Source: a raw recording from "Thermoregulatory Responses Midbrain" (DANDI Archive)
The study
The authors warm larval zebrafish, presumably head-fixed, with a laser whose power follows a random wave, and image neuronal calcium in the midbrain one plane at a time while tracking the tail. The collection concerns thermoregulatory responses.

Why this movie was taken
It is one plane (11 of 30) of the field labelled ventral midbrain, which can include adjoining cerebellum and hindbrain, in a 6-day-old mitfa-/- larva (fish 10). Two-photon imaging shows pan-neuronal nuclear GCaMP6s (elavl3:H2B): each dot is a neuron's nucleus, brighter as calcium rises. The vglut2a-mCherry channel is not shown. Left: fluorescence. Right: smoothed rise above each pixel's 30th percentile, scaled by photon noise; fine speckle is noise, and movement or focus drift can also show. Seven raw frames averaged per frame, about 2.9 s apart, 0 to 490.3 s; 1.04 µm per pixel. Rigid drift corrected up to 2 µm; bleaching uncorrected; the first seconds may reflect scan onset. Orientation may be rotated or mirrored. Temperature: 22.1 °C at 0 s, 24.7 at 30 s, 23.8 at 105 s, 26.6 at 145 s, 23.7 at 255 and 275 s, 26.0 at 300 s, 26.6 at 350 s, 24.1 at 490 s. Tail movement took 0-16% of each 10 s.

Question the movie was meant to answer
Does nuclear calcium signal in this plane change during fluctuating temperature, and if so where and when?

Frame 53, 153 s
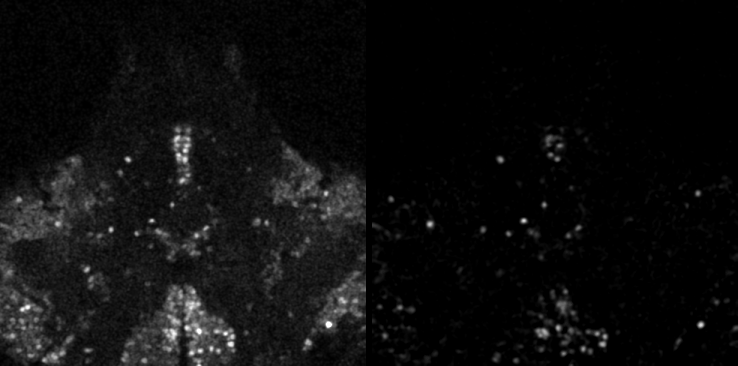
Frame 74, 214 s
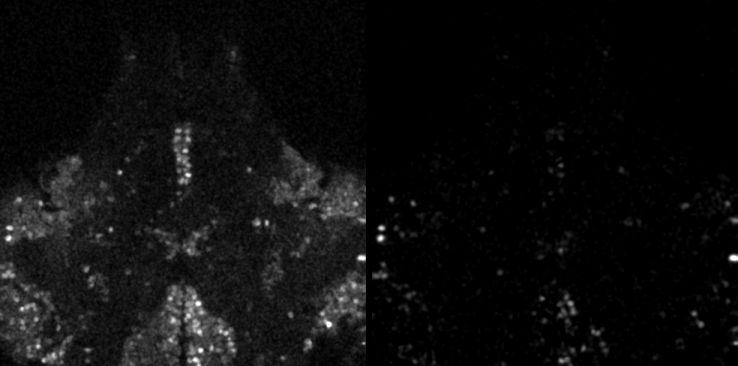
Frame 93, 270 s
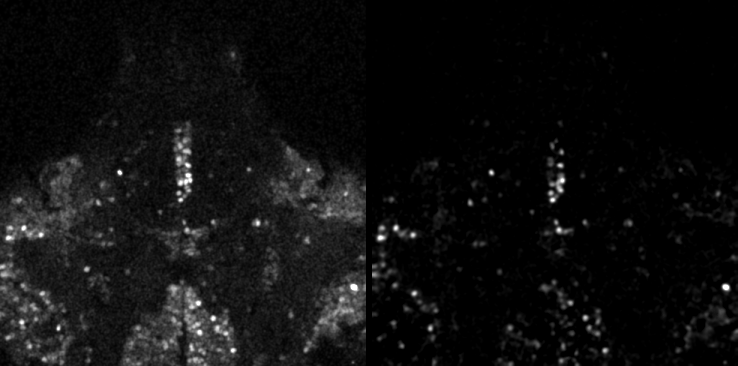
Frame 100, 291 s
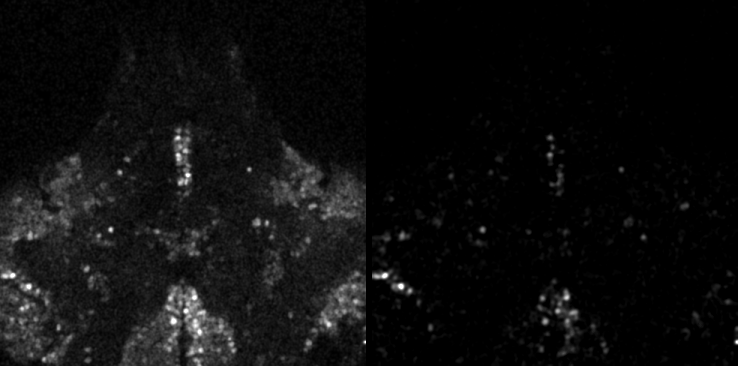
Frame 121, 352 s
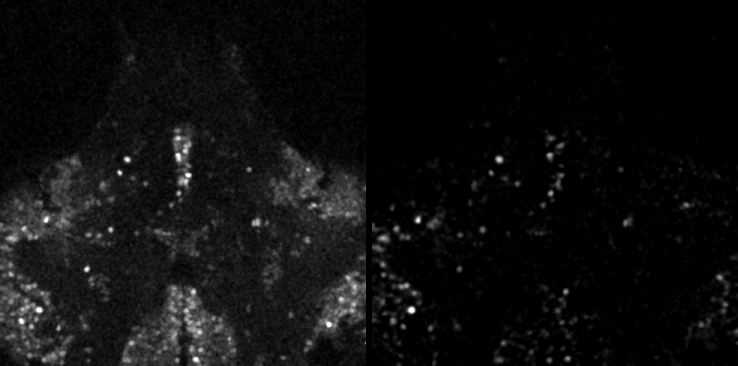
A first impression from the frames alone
The same arc of single nuclei reappears just after both 26.6 °C peaks. Seen: at 153 s several isolated nuclei lie along an arc from near the column tip out to the inner flank. At 361-364 s nuclei at matching positions are visible again, with extra members nearer the column. Two also show at 68 s, just before the bilateral burst, and one lingers at 167 s. The two fullest appearances come as the fish starts to cool from 26.6 °C, with tail movement 14% in the preceding 10 s. The notes describe the two events separately and do not identify them as the same cells. Inference: this could be a fixed, mostly one-sided ensemble, such as sparse projection neurons, recruited at the end of a warm peak or around swimming. A heat-set focal depth that exposes this row is a serious alternative.

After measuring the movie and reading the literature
Three nuclei repeatedly brighten together; warm cause unproven
In one larval zebrafish, three separate nerve cells in a short arc beside the midline brightened together three times in eight minutes, with a weaker fourth time, but the link to warming failed when the two episodes that drew attention to them were left out.

The test that the warm claim most needs came out against it. When both 26.6 °C episodes, which drew attention to these cells, are removed, the link between the trio and temperature falls to r 0.37, below the surrogate 95% level of 0.48 (p 0.13); without the 311 s event it is 0.08. One full event then remains, so power is low, but warm drive is unproven. Swim bouts, turn direction and neighbouring planes could not be tested.

What is seen is narrower. Three of 337 nuclei, B, D and F, occupy the same positions in both episodes, and any two pick out the third as best match. They rise together at 150, 311 and 358 s; at 65 s F is weak and late. The reader missed 311 s. With both warm episodes removed, B-D (0.64) and D-F (0.45) stay correlated but B-F (0.18) does not. B and D are thus a firm pair; F joins in large events. Other nuclei that lengthen the arc follow different groups.

The whole-recording temperature correlation is 0.75, but circular. Only three of six maxima at or above 25.9 °C had a full event: 26.2 °C at 175 s and 26.0 °C at 205 s evoked little, while 24.6 °C at 65 s evoked a partial one. Tail fraction does not predict the trio, yet movement jumps at two events and rising tail fraction has a weak link (r 0.31, p 0.04), so movement remains open.

Image artefact is unlikely but not excluded. Lateral shift was at most 0.1 pixel, and correlations survived removal of five background components, although one component tracks temperature at 0.64. Averaging seven raw frames blurs timing by 2.9 s but would not create three co-fluctuating nuclei. One plane could hide partners on the other side.

Mirror sites hardly rose, but six nuclei were active at all four events, four left and two right. In fish 24, the only comparable plane, a ring of nuclei surrounds a round, probably interpeduncular neuropil (anatomy inferred), and 0 of 28 one-sided triads were warm-linked. Elsewhere, warm-linked one-sided triads occurred in fish 35 (26 of 157, overlapping) and fish 18 (1 of 16), so such triads are not special.

The nearest paper opened, the source PMC10310322, already reports temperature and mixed neurons enriched in the interpeduncular nucleus. Left as new is one small example in one fish: a local co-active group, with cause, sidedness and identity untested.

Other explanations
1. Swim or turn command, or mixed sensory-motor cells (about 0.35). For: tail-moving fraction rises 0 to 14% at 140-150 s and 5 to 14% at 350-360 s; rise in tail fraction r 0.31, p 0.04. Against: tail fraction itself r 0.04, p 0.63; flat at 311 s; the 170-290 s active spell has no full event. Single bouts and direction untested.
2. Spontaneous shared activity that happened to fall at warm peaks (about 0.18). For: held-out temperature test fails; few events. Against: 311 s event.
3. Heat-set focus or image change (about 0.07). For: Z stabiliser in use; one background-texture component correlates 0.64 with temperature and two correlate 0.30-0.31 with the fast part of the trio's trace. Against: lateral shift at events at most 0.1 px; after removing five texture components correlations are 0.79, 0.62, 0.65; neighbours in the row do not join. Planes 10 and 12 were not available, so a small axial shift is not fully excluded.
4. Processing. Averaging seven raw frames (2.9 s) blurs order and onset, so it hides which cell leads and limits timing against the temperature peak, but cannot make separate nuclei co-fluctuate. Single-plane sampling could make a bilateral set look one-sided (about 0.5). Drift correction, gamma and fixed contrast would not select three spots.
5. Bleaching, scan onset, saturation: not the cause of mid-recording local events.

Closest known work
PMC10310322 (opened in part) is nearest: same dataset, temperature and mixed neurons enriched in the interpeduncular nucleus. What is left as new: only that three particular nuclei in fish 10 share transients, on one side in this plane.
PMC12151342 (opened in part): follow-up on mixed-selectivity cells, using predicted activity; no such ensemble in passages read.
PMC10166860 (opened in part): anterior hindbrain heading network arborising in the interpeduncular nucleus; cell bodies dorsal, circular dynamics; passages read do not concern temperature.
PMC5985529 (brain-wide heat circuit): not in the open collection, unread.
PMC11142643 and PMC10545542: search abstracts only.

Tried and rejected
Held-out temperature test: came out against the warm claim. 
Held-out B-F pairing: fails. 
Column-tip and gap nuclei as members: rejected. 
'As the fish starts to cool' as trigger: not established; 150 and 305-308 s half-maxima fall at or just after the maximum, the 355 s one just after cooling begins. 
Tail fraction: no correlation. 
Strict one-sidedness of the wider response: rejected; left (159,127) and (223,57) r 0.54 each, right (139,213) r 0.52; 4 left, 2 right active at all four events. 
Excess of warm-linked nuclei in the plane: 10 against shifted mean 2.8, max 19, not exceptional. 
Fish 24: 1 of 431 nuclei warm r>0.5; best ring pairs there are bilateral (0.78, 0.59). 
Positive control: the triad search recovers B-D-F in the main movie as the only one of 51 one-sided triads with warm r>0.5, though it was found from these peaks.

